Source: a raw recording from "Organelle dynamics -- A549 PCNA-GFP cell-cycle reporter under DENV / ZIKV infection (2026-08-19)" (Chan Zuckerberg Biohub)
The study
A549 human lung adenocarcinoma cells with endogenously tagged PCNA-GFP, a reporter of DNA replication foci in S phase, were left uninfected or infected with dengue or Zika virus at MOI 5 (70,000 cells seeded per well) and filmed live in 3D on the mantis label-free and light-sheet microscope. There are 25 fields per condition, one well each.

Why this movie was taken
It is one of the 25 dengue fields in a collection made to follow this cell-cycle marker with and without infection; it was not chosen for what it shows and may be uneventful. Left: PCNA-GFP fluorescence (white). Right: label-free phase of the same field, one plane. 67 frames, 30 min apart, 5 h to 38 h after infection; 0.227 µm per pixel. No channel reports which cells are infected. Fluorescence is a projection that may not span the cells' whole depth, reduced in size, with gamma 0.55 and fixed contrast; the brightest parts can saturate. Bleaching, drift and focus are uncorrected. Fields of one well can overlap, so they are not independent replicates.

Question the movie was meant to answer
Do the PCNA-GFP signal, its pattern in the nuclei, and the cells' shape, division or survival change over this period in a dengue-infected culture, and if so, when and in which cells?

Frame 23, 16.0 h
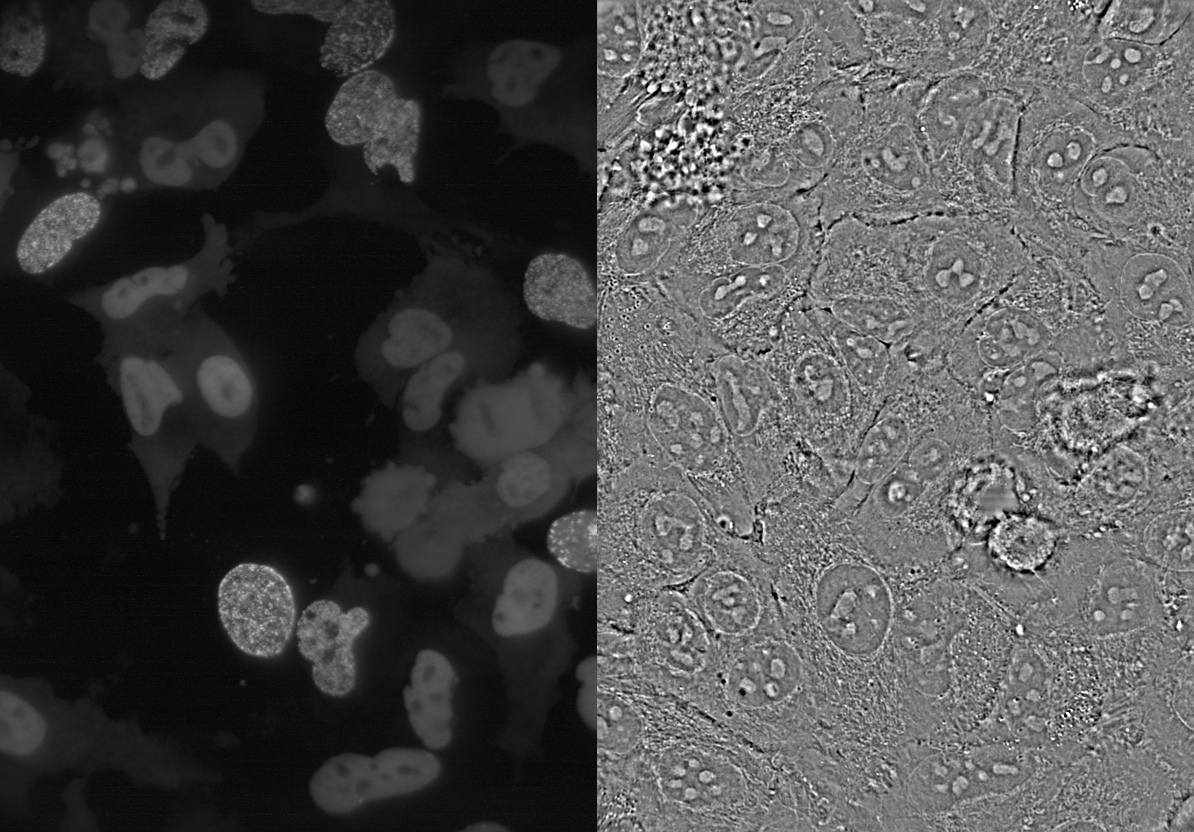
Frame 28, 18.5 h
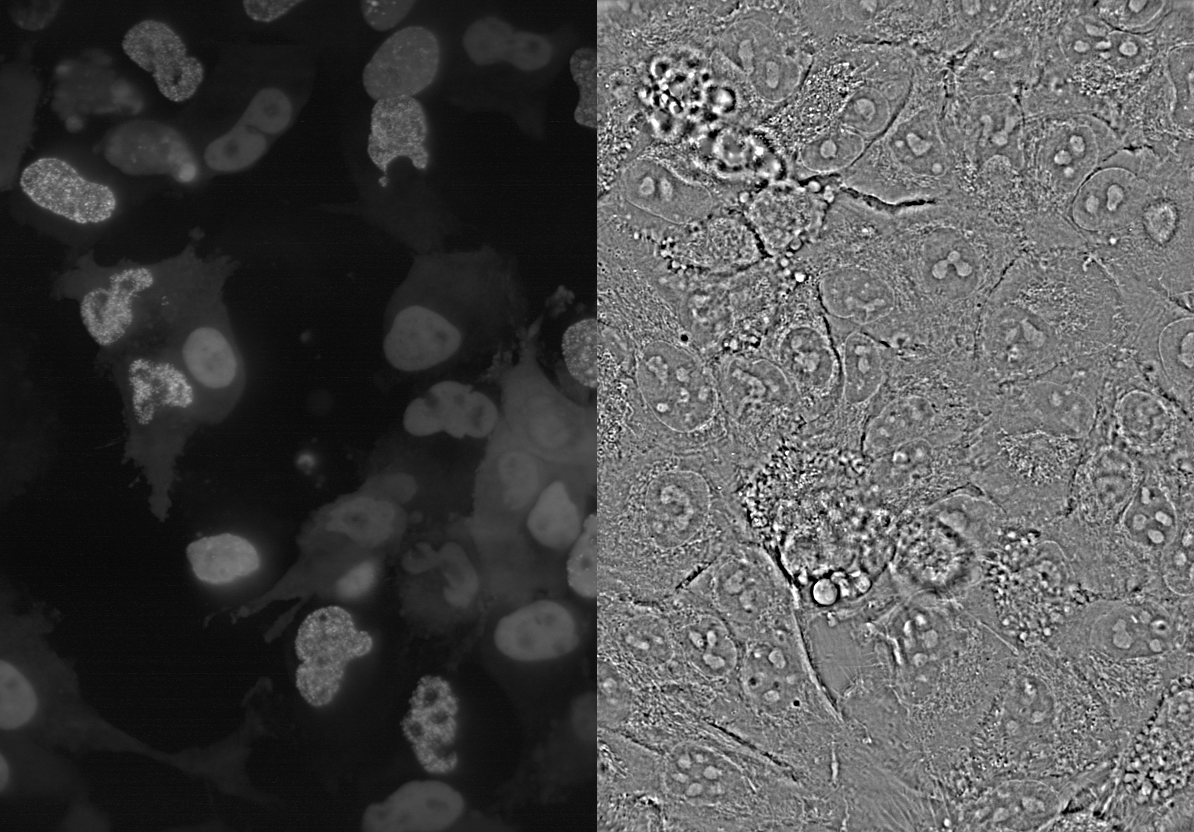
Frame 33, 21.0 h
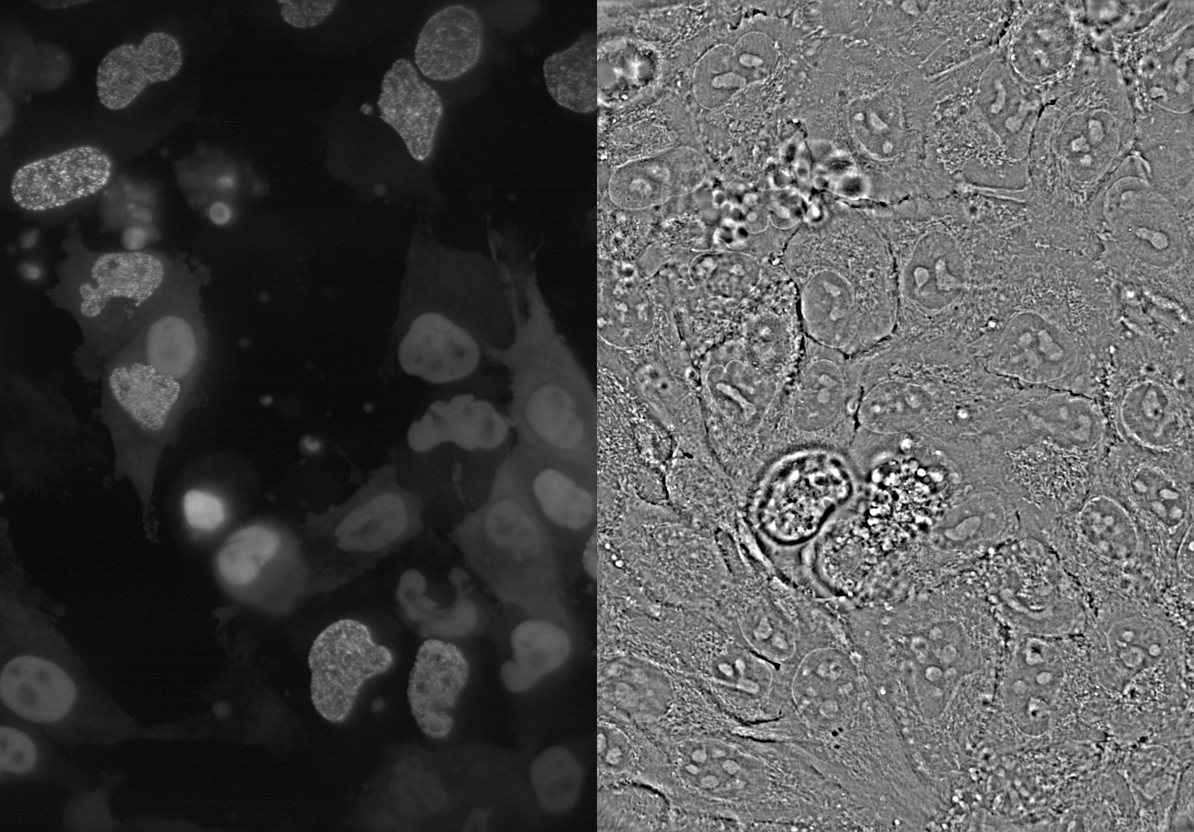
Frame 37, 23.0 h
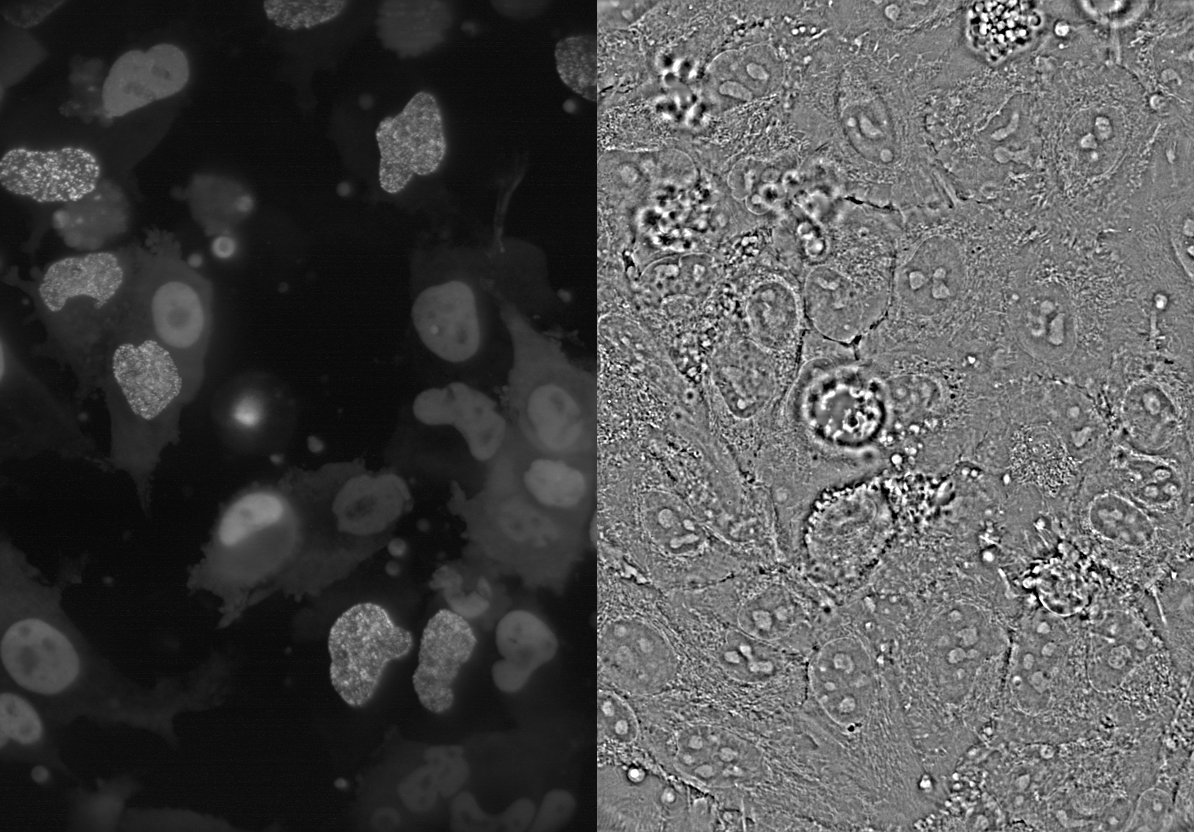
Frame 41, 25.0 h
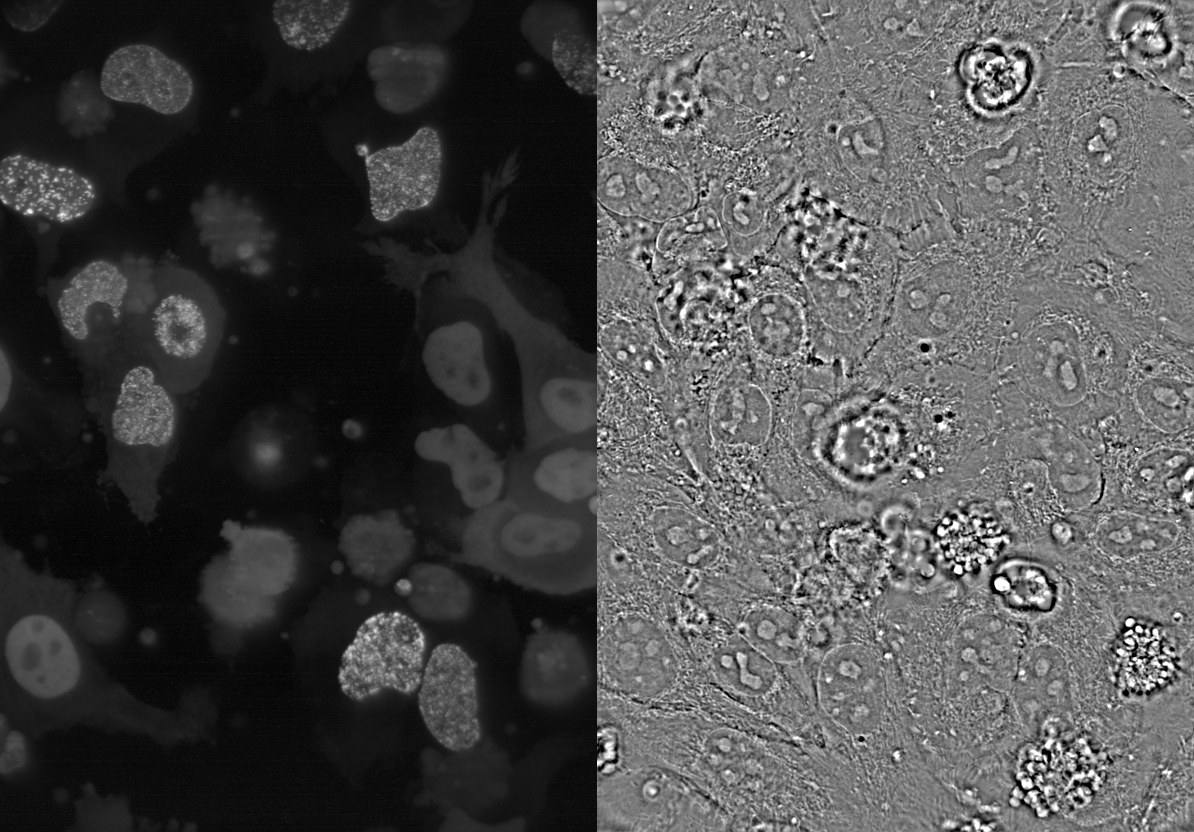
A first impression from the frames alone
Fine replication foci fade without the coarse late-S stage shortly before death. The oval nucleus has dense fine foci, with a strong rim at 16.0 h, yet is largely smooth with tiny dots by 17.0 h and condensed by 18.5 h. Normally exiting nuclei in the same field first gather PCNA into few bright foci and then brighten evenly. The upper-left nucleus also fades from fine foci and dies within about two hours. Together these suggest clamps leaving chromatin before replication is finished, perhaps through fork stalling, dNTP shortage or early apoptotic shutdown. The rim-weighted pattern suggests this cell had reached mid S. Premature loss of foci could be an early predictor of death. The summary counts seven such fades with five deaths, against none in twelve uninfected exits.

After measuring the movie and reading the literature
Dengue-exposed nuclei lose replication spots, sometimes reversibly
In three fields of one dengue-infected well, about 19 nuclei lost the spots that mark DNA copying before the usual final stage, and seven regained them; none of 12 uninfected exits from copying looked like this, but which cells were infected, and why it happens, is unknown.

First, what is missing. No channel shows infection, each condition is one well, and DNA synthesis, DNA content and translation were not measured. Scoring was not blind.

The fading itself is real. The large oval nucleus loses its fine PCNA foci between 16 and 18 h without gathering them into coarse late-S foci, and condenses at 18.5 h. The upper-left nucleus goes smooth by 28 h and fragments by 30 h. Normal exits in the field pass through bright coarse foci.

The first reader missed that the loss can reverse. The upper-left nucleus had already gone smooth at 22.5-23 h and recovered by 24 h, with sharp nucleoli and a neighbour's foci intact. A second nucleus was smooth for about 2.5 h, reloaded and died. In another dengue field one nucleus cycled off, on, off and on before fragmenting. In all, 19 nuclei in three dengue fields lost foci early, three of them weak cases, and 7 of 19 reloaded, four clearly. Against this, 0 of 12 true exits in two uninfected fields did so, and one Zika field gave no true case.

Reloading shows that replication was unfinished in those seven, supporting the idea of clamps leaving early. It argues against simple apoptotic shutdown. As a death predictor it is unproven: 11 of 19 nuclei died, at 0.5 to 7 h, but one lived at least 12 h, one finished S, and nuclei without loss were not followed as a comparison.

Some measurements are untidy. Nuclear median fell about 30% in three nuclei, three fades come close to the weakest control exit in focus brightness, and a few neighbours also fell. A projection could explain the intensity drops and perhaps the shallowest dips, but hardly a nucleus-wide loss and return with sharp nucleoli. In one apparently binucleate cell both nuclei changed together, suggesting a cell-wide cause, but that is one example.

Cause is untested. The nearest paper I opened shows that nucleotide depletion strips PCNA foci and that washout restores them (PMC11765805), so reversibility is known under a drug; its spontaneous, asynchronous and repeated form in a dengue-infected culture is what I did not find in print. Dengue represses host translation in A549, and DENV4 but not Zika arrested it in one study, so intermittent host shutdown is my best guess at about 35%.

Deciding tests: EdU during the smooth phase, a viral antigen or live infection reporter, puromycin labelling, RPA/gammaH2AX, PKR-null cells, and replicate wells scored blind.

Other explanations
1. Nucleotide shortage or checkpoint stalling from another cause (about 30%). For: hydroxyurea strips PCNA foci and washout restores them in the same cell (PMC11765805). Against: nothing measured here.
2. ATP failure or an early step of dying (about 20%). For: 11 of 19 nuclei died, many in 0.5-3.5 h. Against: 7 of 19 reloaded; 0025 #41 later completed a coarse late S; id70 lived at least 12 h.
3. Well-specific stress, medium or light, not virus (about 20%). For: one well per condition. Against: losses are asynchronous and cell by cell.
4. Normal exit with the coarse frame missed (under 5% overall, higher for id70, which stayed smooth and alive). Against: consecutive frames, reloading, 0 of 12 uninfected.
5. Focus, drift, bleaching or projection (under 5% for clear cases, more for the shallow dips #4 and #41 and pale #110).
6. Response of uninfected bystanders: cannot be told.

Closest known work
NEAREST, opened: PMC11765805 (passages read): hydroxyurea removes PCNA foci fast and washout restores them in the same cell. So reversible unloading of PCNA in S is known. Left as new: that it happens without a drug, asynchronously, and in repeated cycles in one cell, in a dengue-infected culture.
PMC10653888 (passages read): DENV4 but not ZIKV causes PKR-dependent translation arrest in A549; the passages concern translation, not PCNA.
PMC5225315 (passages read): DENV and ZIKV repress host translation, including DENV in A549; cites few sporadically oscillating stress granules.
PMC3873964 (oscillating translation and stress granules in virus infection; cited in PMC5225315): tried, not in the open collection; a lead only.
PMC8177694 (abstract only): RNase L block of mRNA export, heterogeneous in single cells; a lead.
PMC6914801, PMC6546911 (abstracts only): ATAD5 unloads PCNA.
PMC3447815 (abstract only): normal early/mid/late PCNA patterns.
Ten searches of titles and abstracts gave no report of virus-associated reversible loss of PCNA foci; this is a limited search.

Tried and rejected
- First reader's "seven fades, five deaths, none in twelve uninfected": recounted. Uninfected 0 of 12 agrees; the main field gives 5 nuclei and 4 deaths, not seven and five.
- Flags rejected after viewing: control 0059 #10 (identity swap); 0025 #4 at f7-9 (edge/swap), #51 (ambiguous late exit), #55 (edge), #141, #181, #186 (debris); 0014 #61, #68, #109 (edge/debris); main #13 (saturated ordinary exit); Zika #25, #36 (coarse exits), #139 (debris). The automatic "recovery" flagged for main id29 at f22 is the dying, shrinking nucleus, not reloading.
- Whole-field focus loss: rejected, asynchronous and neighbours mostly stay textured.
- Irreversible apoptotic fading as sole cause: rejected by reloading and survivors.
- PROJECTION: losing bright spots lowers a projected mean, so the intensity drops are not evidence of PCNA loss; a shallow projection could also miss foci if a nucleus moved in depth. Sharp outlines and nucleoli, whole-nucleus change and gradual partial stages argue against this for the clear cases. Gamma was inverted; saturation affects coarse exits, not fine-focus nuclei.
- Not blind; looser detector not run on Zika.

